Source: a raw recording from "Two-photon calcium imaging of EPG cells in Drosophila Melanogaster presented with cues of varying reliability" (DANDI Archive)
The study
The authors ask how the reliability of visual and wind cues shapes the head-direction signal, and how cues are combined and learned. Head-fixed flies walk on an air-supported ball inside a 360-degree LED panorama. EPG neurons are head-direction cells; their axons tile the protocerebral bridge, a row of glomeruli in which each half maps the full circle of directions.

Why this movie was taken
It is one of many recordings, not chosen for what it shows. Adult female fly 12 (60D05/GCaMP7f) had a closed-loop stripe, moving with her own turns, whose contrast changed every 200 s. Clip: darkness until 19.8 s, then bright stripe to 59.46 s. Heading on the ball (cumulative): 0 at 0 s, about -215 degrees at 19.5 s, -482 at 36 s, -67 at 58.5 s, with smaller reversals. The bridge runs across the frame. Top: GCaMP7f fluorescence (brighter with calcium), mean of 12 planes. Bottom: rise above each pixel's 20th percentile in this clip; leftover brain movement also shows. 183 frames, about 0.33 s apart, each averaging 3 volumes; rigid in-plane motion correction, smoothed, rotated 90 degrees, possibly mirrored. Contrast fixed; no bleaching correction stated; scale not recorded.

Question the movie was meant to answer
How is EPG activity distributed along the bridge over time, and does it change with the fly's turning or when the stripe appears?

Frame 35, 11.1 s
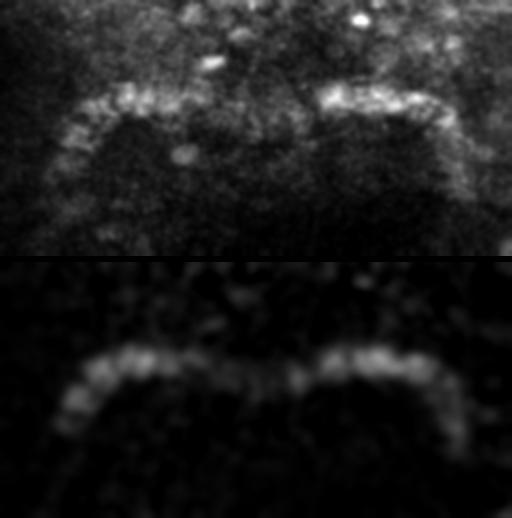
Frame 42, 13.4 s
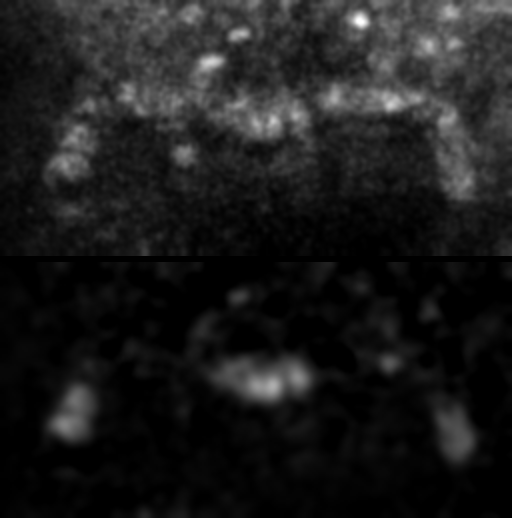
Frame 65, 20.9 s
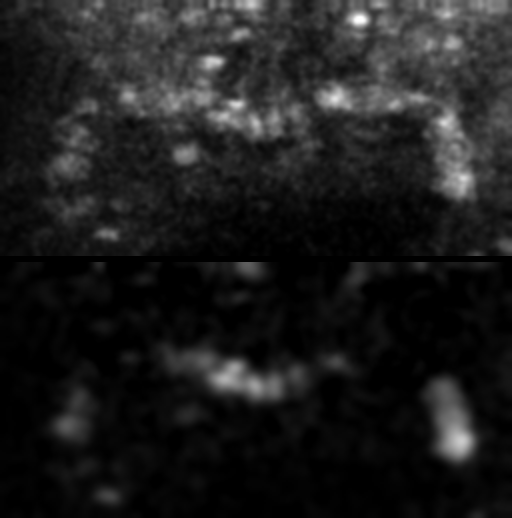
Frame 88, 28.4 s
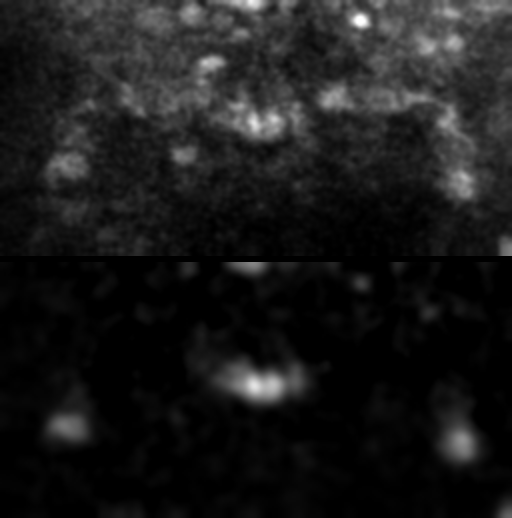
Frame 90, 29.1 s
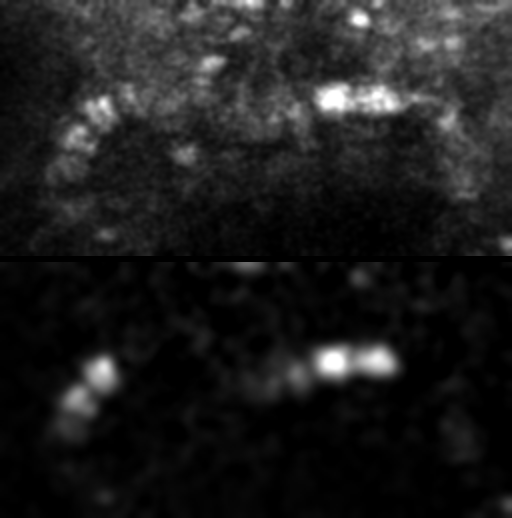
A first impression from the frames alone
Offset resets by about 180 degrees in two stages within 3 s of stripe onset, then stays locked. Seen: between 19.6 and 20.9 s the bump moves about two glomeruli while she turns only 41 degrees. It then moves only about a third as far as her 169-degree turn at 21.0-22.5 s. The rest of the clip tracks almost one-to-one. The correction therefore seems to happen partly as extra movement and partly as withheld movement during a turn. Inference: ring-neuron input pulls against PEN-driven integration until the stripe-matched position is reached, with no single jump.

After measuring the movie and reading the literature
Fly compass realigns after a stripe lights up
In one fly, a compass signal that had drifted about half a circle out of register in darkness moved to a new alignment within about three seconds of a bright stripe coming on and then kept it, as known models of visual correction predict, although this happened only once and similar slips occur in darkness.

One event in one fly (1 of 1 here, 0 of 5 in other movies) shows the compass bump changing its alignment to heading by about 180 degrees within 3 s of a stripe coming on. The tests that would establish cause, many onsets with large mismatch and full-rate heading, could not be run. The only other dark-to-bright clip began nearly aligned and shifted 26-37 degrees, so it is silent on the claim.

What is seen. Before onset the bump had drifted away from heading. From 19.93 to 21.24 s it moved from +31 to -85 degrees, while she turned only +41 degrees between 19.5 and 21.0 s. She then turned 169 degrees the other way and the bump followed by about a third at 0.33 s calcium lag, or a ninth with no lag. Afterwards offset was stable (0.98 at 0.33 s lag). Motion and repeated frames do not explain this.

What is not supported. The two stages are one correction in offset coordinates: -71 then -108 degrees, same sign and similar rate, with the split depending on lag. Nor is 'no single jump' secure. A jump straight to the likely final phase fits poorly, but a partial jump blurred by calcium decay resembles the data.

Cause. A turn integrator plus visual pull fits better than pull alone in 9 of 9 settings, and no pull fails, but these are fits to one event, and later in the clip the same comparison does not separate them. Ring-neuron and PEN roles are inferred; only EPG cells were imaged. Against the stripe as cause, 3 of 47 overlapping dark windows shift at least 143 degrees in 3 s, including one in this fly, and one such slip in fly 11 was followed by 10 s of stable offset in darkness. This partly meets the first reader's own refutation test. The bump broadened after onset, which blur could produce, and the rise in total activity starts by 19.6 s and is mostly within the dark range, so neither is counted as evidence. I put the stripe as cause at 65-70%.

Averaging can smear a jump into a slide, and sparse heading can distort the stages; neither can produce the total shift.

The source paper describes visual pull, a stable offset in bright light, and a figure on these transitions cited for amplitude; its figures could not be seen. The nearest paper opened reports, in mice, resets over seconds when a cue returns after darkness. What remains new is one event's timing relative to a turn reversal. It is an expected correction, worth aligning across many transitions rather than reporting alone.

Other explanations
1. Coincident slip in darkness-like drift. For: 3 of 47 dark windows at least 143 deg, 2 at least 179; fly 11's offset was stable afterwards from 43.5 to 54 s in darkness (0.976), and this fly's from 13.5 to 16.5 s (0.979). Against: fly 11's slips came with fast spins, this fly's with a near-absent bump (vector strength 0.15-0.2); here the timing matches onset and the offset stayed put for 37 s. About 20%.

2. Pure visual capture with turn integration switched off. Against: worse fit in 9 of 9 settings. For: margin is small in some settings (25.2 against 21.5) and an earlier fit gave 22.3 against 16.4. About 10% as the main account.

3. Jump or cross-fade rather than slide. A jump straight to the likely final phase is disfavoured; a partial jump to about -85 blurred by calcium decay is not excluded. This concerns the form of movement, not its cause; undecided.

4. Imaging or display artefact: motion, repeated frames and background do not account for it; lag changes the split but not the total. Under 5%.

5. Correction gated by turns that reduce the mismatch: not needed, and not testable with one event. About 5%.

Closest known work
Nearest opened: PMC10060160 (passages), mouse head-direction imaging. Same: darkness, cue reappears at a shifted place, offset resets over seconds, modelled by an attractor. Differs: mouse, 90 deg, 168 cue events, continuous rotation shown without secondary bumps, network gain falls; here one fly event near 180 deg, form of movement undecided, no demonstrated gain change.

PMC12321575 (source, passages): same flies; ring-neuron pull; bump follows shifted cues in some trials. Differs: no post-darkness reset kinetics in text read.

PMC5440168 (passages): fly bump tracks turns in darkness, with drift and larger low-frequency shifts. Supports the drift and the coincidence rival.

PMC5328262 (passages) and PMC11365315 (passages): models combining landmark and self-motion input, landmark dominating.

PMC9729112 (passages): fly bump-cue offset and dopamine plasticity, not reset kinetics.

PMC3866453: abstract only, rodent cue-conflict model.

PMC4704792 and PMC7753972: not in the open collection.

Left as new: only this single event's timing relative to a turn reversal.

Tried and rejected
Same-sign heading mapping rejected (0.15 against 0.93 in bright stripe). Literal two-stage account not supported. No-pull model rejected for this event (86-112 deg). Linear against sine pull not separable (18.4 against 16.4). Withdrawn after checking: that total activity rises in response to light (the rise starts by 19.6 s and lies mostly within the dark range); that a lasting lock never follows dark slips (fly 11 shows one); that the bump is shown to slide rather than jump. Projection and averaging: the mean of 12 planes and 0.33 s averages, with calcium decay, can turn a jump into an apparent slide and widen the bump, but cannot create a 180 deg change of offset. Taking heading every 1.5 s can create or distort the apparent split into stages. Excerpting hides earlier bright blocks and other onsets.

